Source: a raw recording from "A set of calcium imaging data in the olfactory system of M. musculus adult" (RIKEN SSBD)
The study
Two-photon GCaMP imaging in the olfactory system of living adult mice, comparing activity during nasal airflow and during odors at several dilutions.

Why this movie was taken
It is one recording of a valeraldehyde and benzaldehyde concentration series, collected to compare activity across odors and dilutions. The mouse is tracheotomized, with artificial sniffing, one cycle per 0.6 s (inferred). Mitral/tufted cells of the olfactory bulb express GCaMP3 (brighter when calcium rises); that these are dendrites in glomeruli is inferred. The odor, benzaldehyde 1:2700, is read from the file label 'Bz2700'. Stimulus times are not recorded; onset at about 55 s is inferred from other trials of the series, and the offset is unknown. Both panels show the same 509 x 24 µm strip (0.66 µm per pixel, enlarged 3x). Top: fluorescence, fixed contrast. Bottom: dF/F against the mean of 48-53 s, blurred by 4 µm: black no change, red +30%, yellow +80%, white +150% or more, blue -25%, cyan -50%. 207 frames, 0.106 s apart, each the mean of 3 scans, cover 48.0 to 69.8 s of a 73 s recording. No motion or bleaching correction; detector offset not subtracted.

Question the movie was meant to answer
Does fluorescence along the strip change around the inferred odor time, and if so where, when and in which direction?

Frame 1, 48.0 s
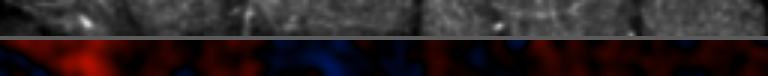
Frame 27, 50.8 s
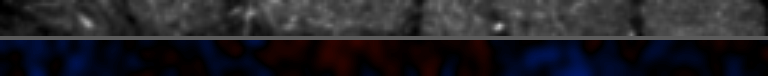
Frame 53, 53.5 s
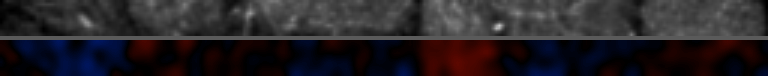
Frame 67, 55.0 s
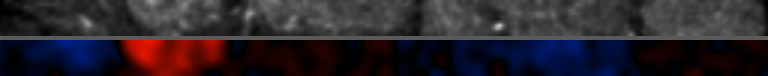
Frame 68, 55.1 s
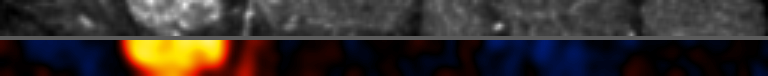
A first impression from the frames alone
Odor changes one glomerulus's sniff phase, and the new phase persists after the response fades. Seen and measured in the notes: the fourth rises with the bright-spot end before odor, peaks about 0.25 s after the first glomerulus during odor, and opposes the bright-spot end from about 66 to 69.8 s. The bright-spot end nearly keeps its phase. Known: mitral/tufted sniff phase varies with glomerulus and odor. Inference: airflow-driven and odor-driven bursts have different delays, so a persistent shifted phase would be a trace of residual odor drive even at low amplitude. Inhibition timed by earlier-phase glomeruli is another possibility.

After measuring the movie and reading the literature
Glomerulus stays late in the sniff after odor
In a mouse given benzaldehyde, one olfactory relay station that had pulsed in step with a nearby reference spot slid to almost the opposite moment of each sniff and stayed there to the end of the movie while it was still partly active; leftover odor is a likely but untested cause.

The tests that would settle the cause cannot be run: no airflow, valve or odor-sensor trace exists, and no nose flush was recorded. What follows is a firm timing observation with an inferred cause.

Glomeruli brighten once per artificial sniff, even before odor. The reader said that benzaldehyde shifts this timing in the fourth glomerulus and that the shift outlasts the response.

The shift is real. Before odor the fourth glomerulus peaks with the bright reference spot (-9 deg). It slides later during odor, to +75 and +109 deg, and by the end is almost opposite, near -165 deg. Cycle-by-cycle estimates agree, as does a fixed clock. Motion is too small, subtraction of neighbouring dark gaps changes little, and an injected unshifted rhythm is recovered without bias.

'After the response fades' is wrong here: the glomerulus is still 22% above baseline with a larger rhythm than before. Nor is it the only one to end late: the fifth does too.

Across the five movies, 10 of 25 domain-trials remain at least 15% raised at the end. All 10 are late (mean -161 deg, R=0.97), although they were scattered before odor (R=0.19, 7 measurable) and during it (R=0.55, 8 measurable). Only 4 of the 10 moved there from a clearly different measured phase; 2 were late already, 3 had no measurable earlier rhythm, and 1 moved little. In the fourth glomerulus itself, weak valeraldehyde is followed by full return of level and phase in 2 of 2 movies.

The best reading is that weak residual odor adds a late rhythm to the early airflow rhythm (about 60%). Evidence against it: after strong valeraldehyde the fourth glomerulus is back to baseline level but still shifted (-103 deg), which suggests loss or inhibition of the early drive; and the second glomerulus beats late before odor in 4 of 5 movies, so late timing does not by itself mark leftover odor. Late mitral activity outlasting early tufted activity in the same glomerulus is also open.

The nearest opened work, PMC6597857, attributes brief post-odor transients to incomplete clearance. PMC4672005 reports delays at lower concentration, far smaller than here. PMC7378796 covers mitral and tufted sniff phase. The likely source, Iwata 2017, and the odor-afterimage paper of Patterson 2013 could not be opened. What remains as new is the shared late phase in still-raised glomeruli, from one mouse, one strip and five trials. Recording airflow and odor at the nose while flushing it after odor would test it: residual odor predicts a prompt return of the old phase.

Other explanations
The first two can act together with the best explanation or replace it; shares are for being the main cause.
Late mitral activity outlasting early tufted activity in the same glomerulus, about 20%. For: differing mitral and tufted sniff phases and longer mitral responses are published. Against: nothing measured; cell types cannot be separated.
Inhibition or loss of the early drive, about 12%. For: Va 1:300 G4; the early rhythm of G1 and G3 is also weaker after odor in several trials. Against: main G4 ends with a larger opposite rhythm on a raised level.
An odor-independent lasting change of timing, about 5%. For: Va 1:300 G4. Against: full return in 2 of 2 weak-odor movies.
Motion, detrending, light spread, saturation, about 3%.
Why residual drive would be late is a separate question: long latency at low concentration, or odor washing back in the outward half of the cycle. Neither can be tested without an airflow trace.

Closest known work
Nearest opened: PMC6597857, imaging of mitral/tufted cells with artificial inhalation. Same: small transients just after odor are put down to incomplete clearance of odorant. Differs: one inhalation per 4 s, and no phase reversal in the passages read. Left as new: the shared late phase of still-raised glomeruli after odor.
PMC7378796 (opened): differing mitral and tufted sniff phases and odor-evoked mitral phase advance; no post-odor phase in the passages read.
PMC4672005 (opened): lower concentration and adaptation delay responses by about 3-24 ms; it quotes 50 ms per tenfold dilution under anesthesia. Same direction, far smaller than the slide here.
PMC8691435 (opened): airflow and odor responses superimpose in honey bee glomeruli; no sniff phase.
PMC8059884 (opened): latencies specific to glomerulus and odor; some responses return slowly after offset.
Not opened: Iwata 2017; Patterson 2013, PMC3761593 (not in the collection), odor afterimage, possibly close.

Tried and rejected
Could processing have made it? Frames average 3 scans at 9.4 per s, about 5.7 per sniff, enough for the first harmonic but not for onset latency or burst shape. The averaging is the same throughout, so it cannot produce a change. The excerpt ends at 69.8 s of 73 s, so later recovery cannot be seen. I inverted the display gamma; the unsubtracted offset scales amplitude, not phase. G4 has no saturated pixels; other domains have up to 2.9% during odor and none at the end. A single plane mixes dendrites of several cells, which could mimic a phase change (mitral/tufted rival).
Also checked: reference drift, motion (<=0.03 px in G4), gap subtraction (-4, +106, -164), injection control.
Withdrawn from my first version: the mean of 11 'difference' vectors as main evidence, since loss of an early rhythm alone gives about 180 deg; one of those 11 was also at 152. Replaced by measured phases. Return between trials is not claimed, since trial order is not recorded.

